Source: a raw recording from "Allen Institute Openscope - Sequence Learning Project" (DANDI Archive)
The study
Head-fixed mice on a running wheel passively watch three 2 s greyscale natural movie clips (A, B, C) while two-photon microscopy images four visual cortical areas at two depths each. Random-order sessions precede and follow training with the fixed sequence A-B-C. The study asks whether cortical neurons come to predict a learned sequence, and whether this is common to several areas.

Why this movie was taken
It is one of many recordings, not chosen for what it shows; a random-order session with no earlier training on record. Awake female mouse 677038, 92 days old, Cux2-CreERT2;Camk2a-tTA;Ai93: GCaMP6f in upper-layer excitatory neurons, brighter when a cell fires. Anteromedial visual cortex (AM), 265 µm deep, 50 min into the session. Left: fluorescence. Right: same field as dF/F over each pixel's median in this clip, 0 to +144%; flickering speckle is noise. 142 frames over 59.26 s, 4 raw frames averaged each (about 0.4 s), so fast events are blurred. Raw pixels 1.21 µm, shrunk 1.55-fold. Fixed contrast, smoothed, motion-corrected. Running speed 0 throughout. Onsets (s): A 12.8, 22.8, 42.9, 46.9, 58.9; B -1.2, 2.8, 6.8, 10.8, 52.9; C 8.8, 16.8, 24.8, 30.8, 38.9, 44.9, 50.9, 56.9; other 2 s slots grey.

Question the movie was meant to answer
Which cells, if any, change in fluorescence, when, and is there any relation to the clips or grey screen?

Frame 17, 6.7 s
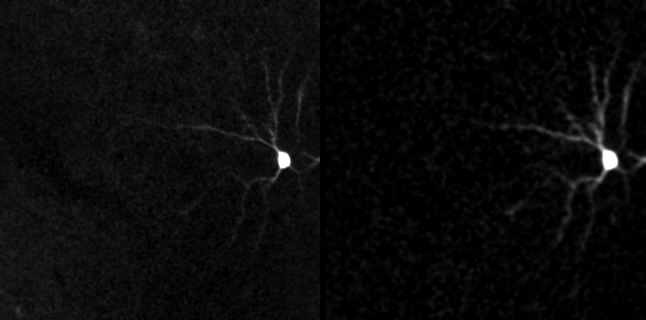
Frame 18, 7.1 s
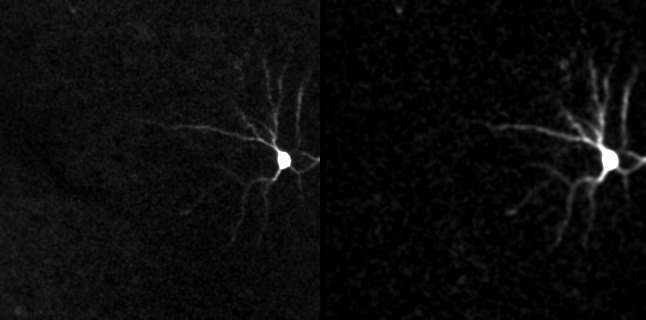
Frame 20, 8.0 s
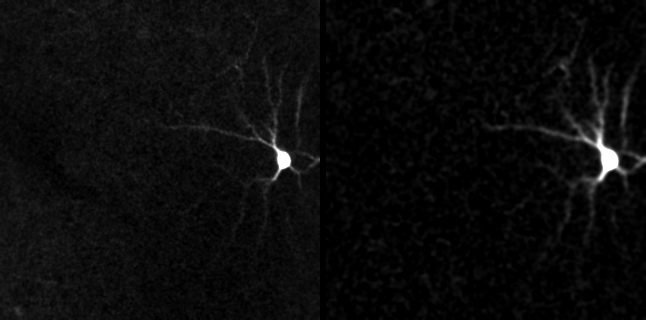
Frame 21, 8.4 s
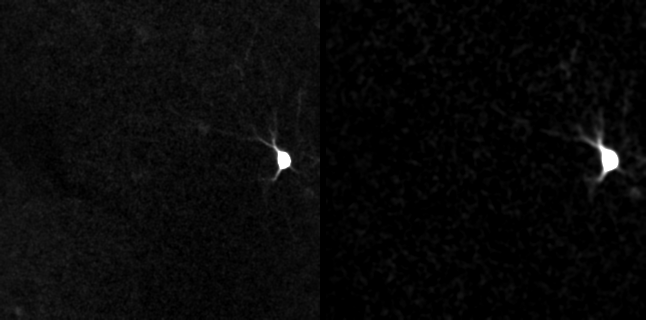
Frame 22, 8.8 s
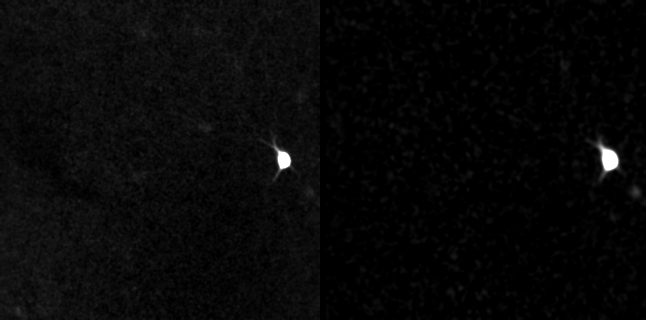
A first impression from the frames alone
One soma recovers slowly after a long spike train but quickly after a brief burst. Seen: after the train at 6.7 to 8.0 s the branches empty within about 3 s, but the soma stays saturated until about 12 s and reaches its median only near 21.9 s (time constant about 2.6 s in the notes). After the 41.6 s burst the same soma is back in about a second (about 0.5 s). The tail is confined to the cell body, while dendrites and stubs are empty. At 41.6 s the somatic dF/F looks slightly weaker in its centre, whereas the tail at 3.4 to 5.0 s and 13 to 18 s looks filled and uneven. Established: small dendrites clear calcium faster, and nuclear calcium rises and falls more slowly than cytoplasmic calcium. Inference: the long train may load a second compartment (nucleus or intracellular stores) that the short burst hardly reaches, so the tail would report integrated spiking rather than current spiking. Hidden sparse spikes, a saturated pump or a saturated indicator are alternatives.

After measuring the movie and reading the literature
Long firing leaves one cell body glowing longer
In one unusually bright mouse cortical neuron, the cell body stayed lit for over ten seconds after one long bout of activity although its branches had gone dark, whereas after one short bout the same pixels faded several times faster.

The decisive tests could not be run: decay against burst size across the whole session, a nuclear marker, and a spike recording. What follows is one neuron, one long train and one clean burst.

The difference the first reader saw is real. The soma is clipped on the display for most of the first 18 s, so I compared unclipped pixels at similar brightness. In 93 of 102 testable soma pixels the signal faded more slowly after the train; 9 did not. In mid-soma, 79% remained over the next two frames after the train and 36% after the burst. Rim decay was 2.4 s against 0.65 s.

This alone does not prove changed kinetics, because a late tail is compared with an early decay. I therefore fitted a fixed fast-plus-slow kernel to the burst and drove it with dendritic signal. It underpredicts the tail at least two-fold for slow constants up to 4 s. Saturating dendrites or a nonlinear indicator might still close that gap.

The tail sits mainly in the cell body, later in its lower core. Far dendrites clear equally fast after both events; near dendrites and stubs slow about two-fold. Dendrites were at baseline during the tail but bright in the burst, which argues against continued backpropagating firing. The burst also leaves a small core residue, so the idea that it hardly reaches a second compartment is not supported. For the core itself, burst decay is too noisy to fit well.

Other cells temper the result. None of 98 active regions had a fitted decay above 2.2 s. Yet 5 of 6 testable regions also decayed more slowly after a larger event at matched level. Re-firing spoils several of these pairs, but at least one looks fair. Milder slowing may therefore be ordinary.

Processing could contribute. Four-frame averaging blurs fast decay, smoothing mixes rim with core, the fixed contrast clips the peak, and the excerpt starts with the cell already loaded. None readily makes the same unclipped pixels take seconds longer to fade. Raw detector saturation and axial motion remain unmeasured; in-plane drift is negligible.

The best guess is slow clearance or strong buffering in the core of a bright, apparently nucleus-filled soma. The nucleus is an inference, and free calcium exchange across the nuclear envelope argues against a barrier. The nearest known result is use-dependent slowing of GCaMP6f in boutons, about 1.7-fold. Nucleus-filled neurons are known to behave abnormally. What remains new is one in vivo example of a long soma-core tail with dark dendrites. Its practical message is modest: in this cell, slow somatic decay is probably not continued firing.

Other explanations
1. Hidden spikes sustaining the tail: dendrites -5 against 145 in the burst at a similar rim signal. Needs spikes that do not invade dendrites. 0.05.
2. A fixed fast-plus-slow decay that sums linearly, with no load dependence: underpredicts the tail 2-fold or more with every slow tau tried from 2 to 4 s. Dendritic saturation or indicator nonlinearity could close the gap. 0.15. This still allows a slow compartment, but not one loaded out of proportion.
3. Indicator saturation or use-dependent slowing: real for GCaMP6f, 78 to 130 ms for 1 vs 10 spikes in boutons. Against as sole cause: far dendrites of this cell do not slow. Sole cause 0.1; likely contributor.
4. Saturated pumps, mitochondrial or store release: indistinguishable from the best explanation with these data. 0.1 as sole cause.
5. Display clipping: not the cause, since only unclipped pixels were compared. Raw detector saturation during the train is untestable. 0.02.
6. Motion or focus: field shifts <=0.05 px; axial movement not measured. 0.03.
7. Sick or overexpressing neuron: compatible with any of these; no independent test.
Rivals overlap, so probabilities are not exclusive.

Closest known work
Nearest: PMC12045362 (passages read). GCaMP6f decay slows after 10 spikes versus 1 in boutons, about 1.7-fold, 78 to 130 ms. Same: use-dependent slowing. Differs: boutons in slices, milliseconds, no soma/dendrite comparison. What is left as new is one in vivo example of a seconds-long, soma-core tail with dark dendrites.
PMC1950097 (passages read): uncaged calcium crosses the nuclear envelope freely in hippocampal neurons, with no detectable nuclear-cytoplasmic difference during decay. Supports nuclear loading; argues against a slow nucleus behind a barrier.
PMC9699699 (passages read): nucleus-filled GCaMP6 neurons behave abnormally; in culture GCaMP6m events are much wider than GCaMP-X. No train/burst test in one cell in the passages read.
PMC8060029 (passages read): GCaMP6 L2/3 calibration including Cux2-f; all 213 neurons nucleus-excluded; 1-5 spike events. Does not cover heavy trains in filled cells.
PMC5604087 (passages read): epileptiform events in 1/7 Cux2;Camk2a;Ai93 mice. Background only.
PMC2262942 (passages read): somatic GCaMP2 kinetics; no nuclear comparison in passages read.

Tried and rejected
Against or limiting the claim: 9 of 102 pixels did not slow; 5 of 6 other testable regions were also slower after a larger event, so slowing alone is not special, though several pairs are contaminated by re-firing; residue after the burst contradicts 'hardly reaches'; the core's burst decay is ill-defined (3.7 +- 1.9 s, frames 102-109) and does not differ from its tail value of 2.2 +- 0.3 s; upper core fit after the train 1.06 +- 0.43 s (3 pixels) is not clearly slower than after the burst, 0.65 +- 0.09 s; near dendrites and stubs also slow about two-fold, so slowing is not strictly somatic.
Rejected: clipping, in-plane drift, hidden backpropagating spikes as main cause. Not used: the 1.3 s event, which rides on earlier load. Small steps in the core tail are within noise (sd about 100) and lack dendritic partners.
Cannot be run here: full-rate session-wide bursts, nuclear marker, spike recording.

